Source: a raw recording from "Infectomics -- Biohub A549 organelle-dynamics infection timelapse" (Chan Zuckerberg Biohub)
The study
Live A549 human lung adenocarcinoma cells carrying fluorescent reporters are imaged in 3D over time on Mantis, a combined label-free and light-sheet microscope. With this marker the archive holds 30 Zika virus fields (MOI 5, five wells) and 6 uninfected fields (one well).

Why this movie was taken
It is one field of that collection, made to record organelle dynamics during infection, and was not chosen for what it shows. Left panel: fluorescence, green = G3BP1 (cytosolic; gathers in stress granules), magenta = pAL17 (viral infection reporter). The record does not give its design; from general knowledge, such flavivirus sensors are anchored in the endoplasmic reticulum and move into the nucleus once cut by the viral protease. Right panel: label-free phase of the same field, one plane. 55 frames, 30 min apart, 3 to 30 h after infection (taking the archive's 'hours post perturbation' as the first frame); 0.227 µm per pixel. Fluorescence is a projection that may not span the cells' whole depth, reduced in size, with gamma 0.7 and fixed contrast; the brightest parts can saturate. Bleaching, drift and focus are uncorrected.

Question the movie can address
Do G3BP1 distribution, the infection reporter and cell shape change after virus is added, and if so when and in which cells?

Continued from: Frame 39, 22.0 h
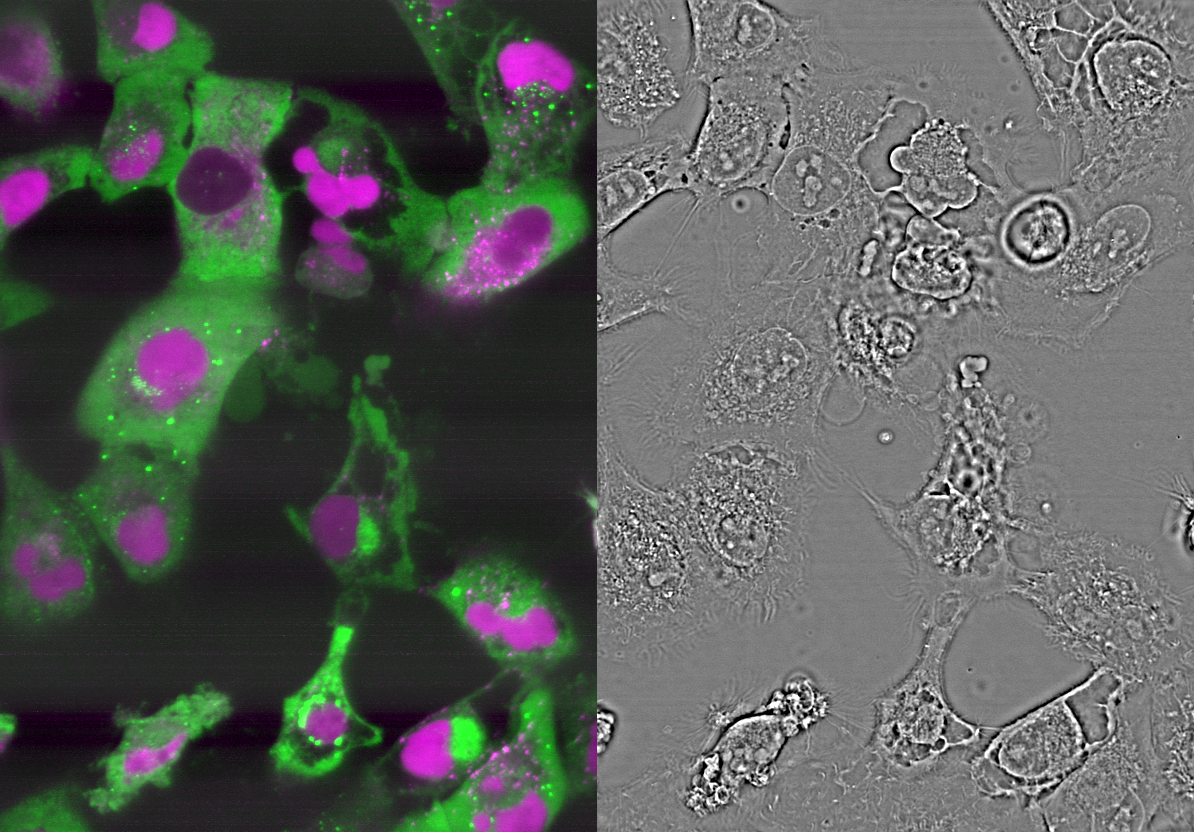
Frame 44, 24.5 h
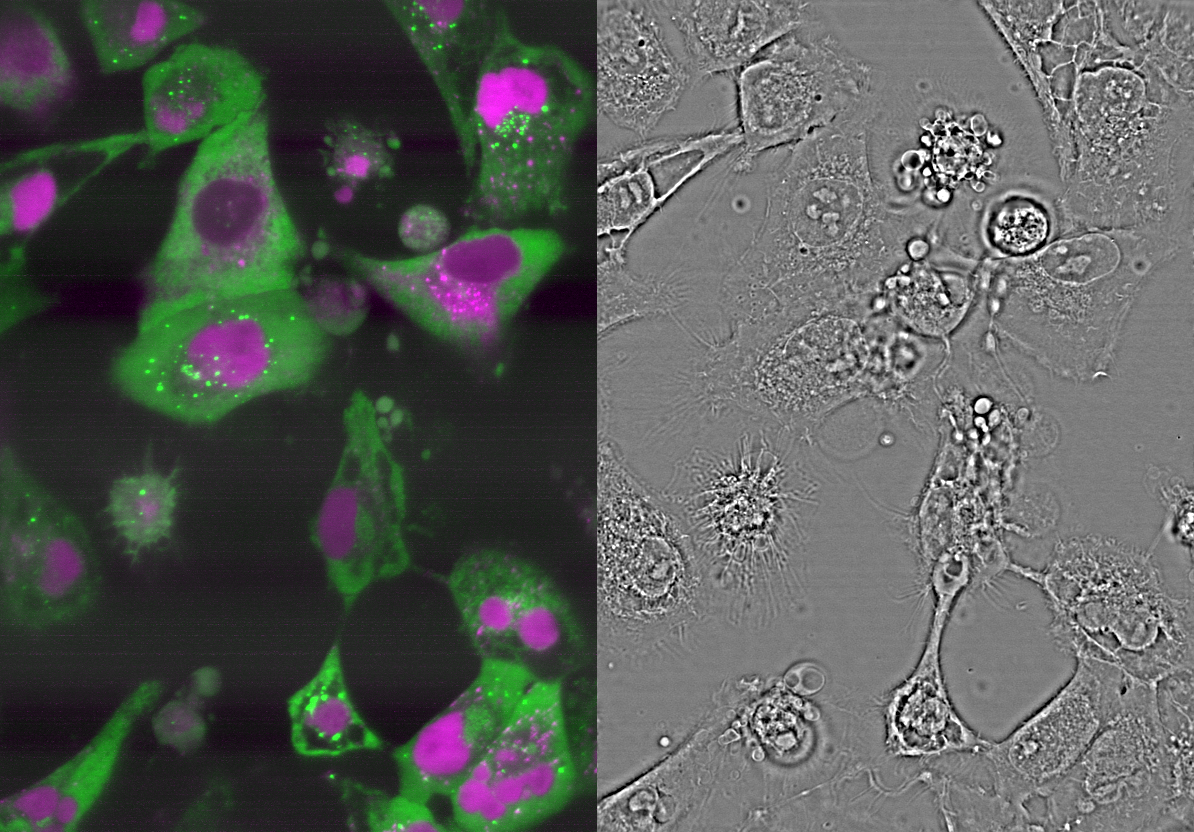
Death keeps advancing cell by cell, and it now takes the cell with the brightest, lobed nuclear reporter among the central remnants. Large G3BP1-free vacuoles surround its nucleus while it stays spread to 23.5 h; by 24 h it is a cluster of blebs that has lost most reporter and G3BP1, and at 24.5 h a shrunken, reporter-bright nucleus remains at its centre. This sequence combines the vacuolation reported before paraptosis-like death in Zika infection (PMC6971992) with a contractile, apoptosis-like collapse, so the mode is mixed. The ragged lower-left cell loses its nuclear reporter by 23.5 h and is a pale sphere by 24.5 h, confirming its death.

The triangular cell's lower neighbour stays spread with puncta until 24 h, then collapses onto radiating retraction fibres by 24.5 h, resembling the earlier contractile deaths. The triangular cell keeps distinct granules yet remains spread, so granules do not mean immediate death. Puncta sharpen in an upper-left cell that vacuolated and recovered earlier, and appear in another at the top edge, while the weak-reporter cell stays diffuse and briefly holds two new vacuoles at 24 h, still consistent with stress tracking cleavage.

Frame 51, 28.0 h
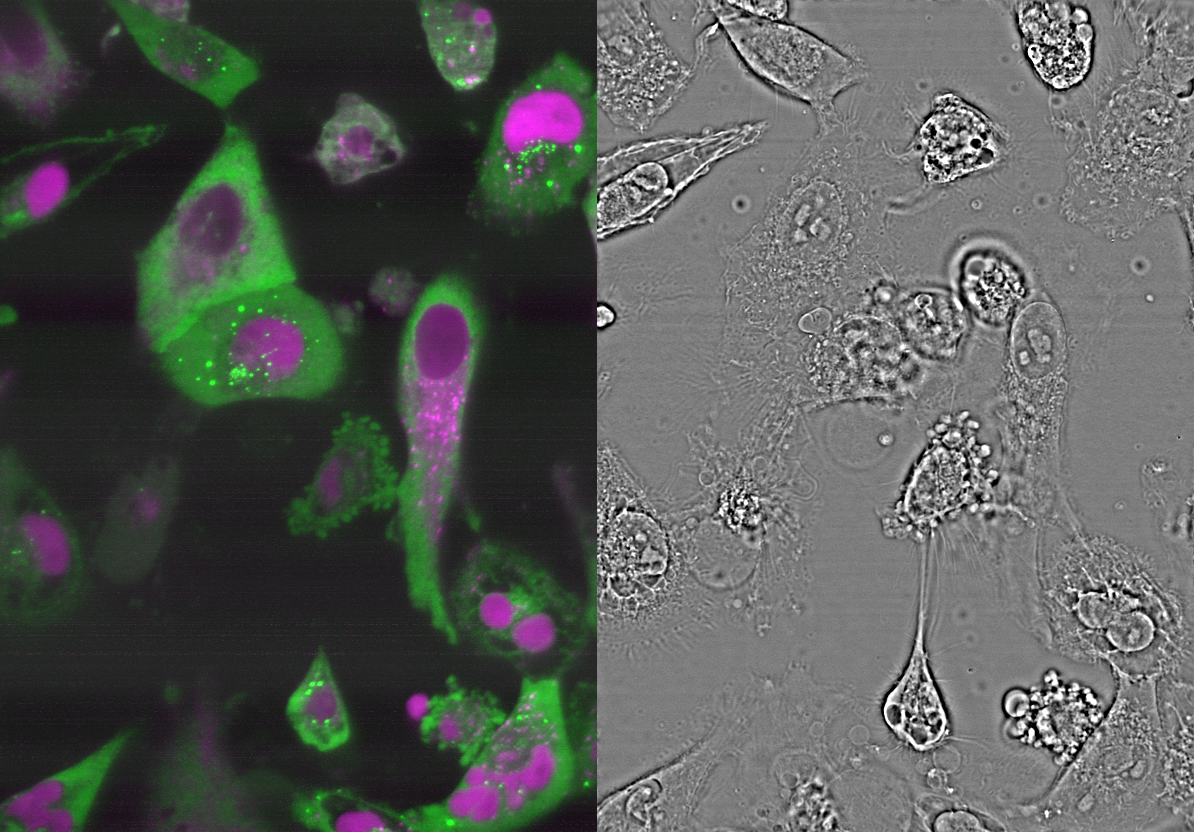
Reporter-positive cells keep failing in abrupt steps, while the two weakest-reporter cells stay diffuse for G3BP1 and spread. One of these, to the right of the remnants, swings round after 26 h and by 28 h is a long spindle, its reporter puncta strung behind the nucleus, so its motility is intact. The other, above the triangular cell, gains thin G3BP1 lines across its nucleus, probably cytoplasm-filled nuclear envelope folds.

The upper-right-edge cell that formed granules at 12.5 h and later filled with vacuoles collapses into blebs by 25 h; by 26 h it is a compact body with reporter-rich spheres, probably nuclear fragments. A top-edge cell at the upper left rounds at 26.5 h and is bleb debris by 27 h. The collapsed cell below the triangular cell balloons by 25 h and pales to a ghost. A lower-right cell with strong nuclear reporter is spread at 27 h but a bleb cluster with reporter-rich bodies by 27.5 h, resembling apoptotic fragmentation. The central vacuolated cell contracts and blebs by 28 h without clear granules, so visible granules are not required for collapse. The triangular cell and the brightest upper-right cell keep granules and remain spread, so neither sets the timing.

The bleb cluster among the remnants re-forms by 25 h into a vacuolated body retaining some G3BP1.

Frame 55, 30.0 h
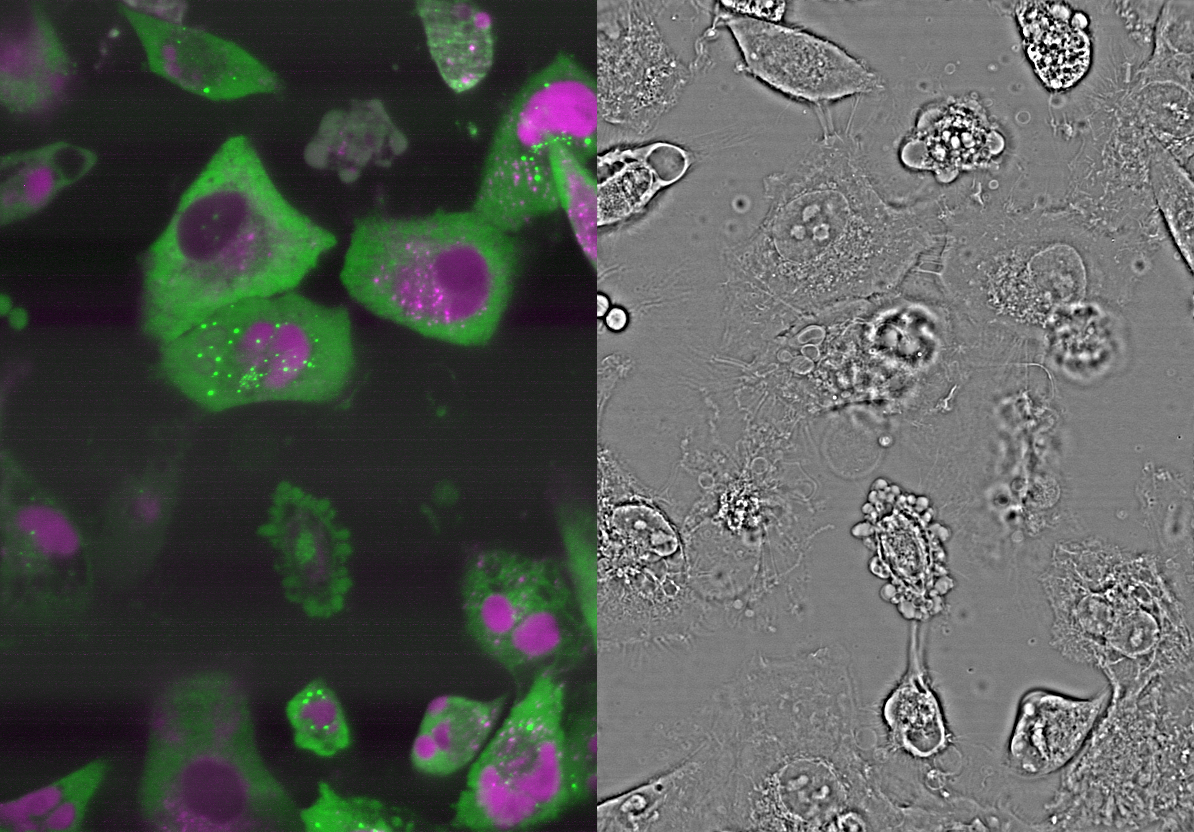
Cells with weak nuclear reporter keep moving and stay diffuse for G3BP1 to the end, while heavily stressed neighbours fail in steps, some with partial recovery. The long spindle's rear thins by 29.5 h and is withdrawn by 30 h, leaving a broad cell, as in a normal migration cycle. Another weak-reporter cell spreads up from below into vacated space.

The vacuolated body among the remnants persists to 29.5 h, then balloons and loses its nuclear reporter and most G3BP1 by 30 h, probably its final rupture. The central blebbing cell smooths and re-spreads at 29 h, then blebs again. Its nuclear reporter fades to near background while G3BP1 appears over the former nuclear area, so simple whole-cell leakage does not explain the loss; a failing nuclear envelope could, although thickened overlying cytoplasm may contribute. The lower-right bleb cluster smooths by 29.5 h and holds several reporter-rich bodies, perhaps nuclear fragments, with its cytoplasm still retained, so its membrane has not yet failed.

The triangular cell keeps its granules as its nucleus becomes bilobed, so condensation and collapse remain separable. Stress and collapse therefore tend to follow nuclear reporter, the pattern expected of infection and absent from uninfected fields, though no viral stain confirms it here.

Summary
Zika translates its genome on the ER, where viral protease could cut the reporter and release its fluorophore to the nucleus. Halted translation can also condense G3BP1 with mRNA into stress granules. Until about 9 h the A549 cells ruffle, migrate and divide with diffuse G3BP1. Reporter moves first: the long G3BP1-rich cell's nuclear signal more than doubles between 5 and 9 h, others follow, and by 12 h the median measurable nucleus is 1.8 times its cytoplasm, up from 0.8 at 3 h. Granules come next, at 9.5 h in the long cell, 10 h in a lower-left daughter, and other cells from 12.5 h, often reversibly. Nuclei indent and G3BP1-free vacuoles enlarge from about 14 h. From 18.5 h cells collapse, bleb or rupture one by one, while weak-reporter cells remain spread and diffuse for G3BP1 at 30 h. The pattern fits asynchronous infection, translation stress and mixed modes of death.

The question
Yes for timing, partly for cause. All three features change, asynchronously, and in the cells followed the reporter leads. In the long cell, the outer lower-left daughter, the central, broad and triangular cells, nuclear reporter rises about one to several hours before puncta; the triangular cell, latest of these, rises from 17.5 h and becomes punctate at 20.5 h. Collapse spreads after 18.5 h. Two uninfected fields from one well, imaged alike, keep nuclei dimmer than cytoplasm (median ratio 0.5 to 0.9) to 30 h, show no spread of granules and stay populated and dividing, so light alone is an unlikely cause. A second infected well shows the same nuclear rise, granules and collapse. One cell whose nucleus never rose stays diffuse and spread. Absolute brightness misleads, because low-expressing cells can be strongly nuclear. Neither reporter nor granules fix the time of death. Without a viral stain or confirmed reporter design, infection of each cell is inferred, and vertical overlap remains possible.

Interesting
First, G3BP1 gathers beside indented nuclei, and in the long cell a ring there at 7 h precedes the scattered granules. In Zika-infected Huh7 cells G3BP1 colocalizes with double-stranded RNA (PMC6613768), so these may be viral replication areas rather than stress granules, or simply crowded cytoplasm. I am sure of the pattern, less of its meaning. Full 3D stacks with staining for double-stranded RNA, NS3, ER and Golgi would test it.

Second, granules form, dissolve and re-form after the reporter rises, although in that Huh7 study only about 10% of infected cells had TIA-1 granules at 24 h. Snapshots may undercount cycling granules, and high G3BP1 may lower the threshold here. I am confident of the cycling, unsure of the cause. Staining for PABP and phospho-eIF2α, and PKR knockout, would help.

Third, the central blebbing cell loses nuclear reporter by 29 h but keeps G3BP1, which appears over the former nuclear area. Its nuclear envelope may fail before its plasma membrane, or the fluorophore may be degraded. I am fairly sure of the loss, not the mechanism. A membrane-impermeant dye, a nuclear-envelope marker and caspase inhibition could separate these.

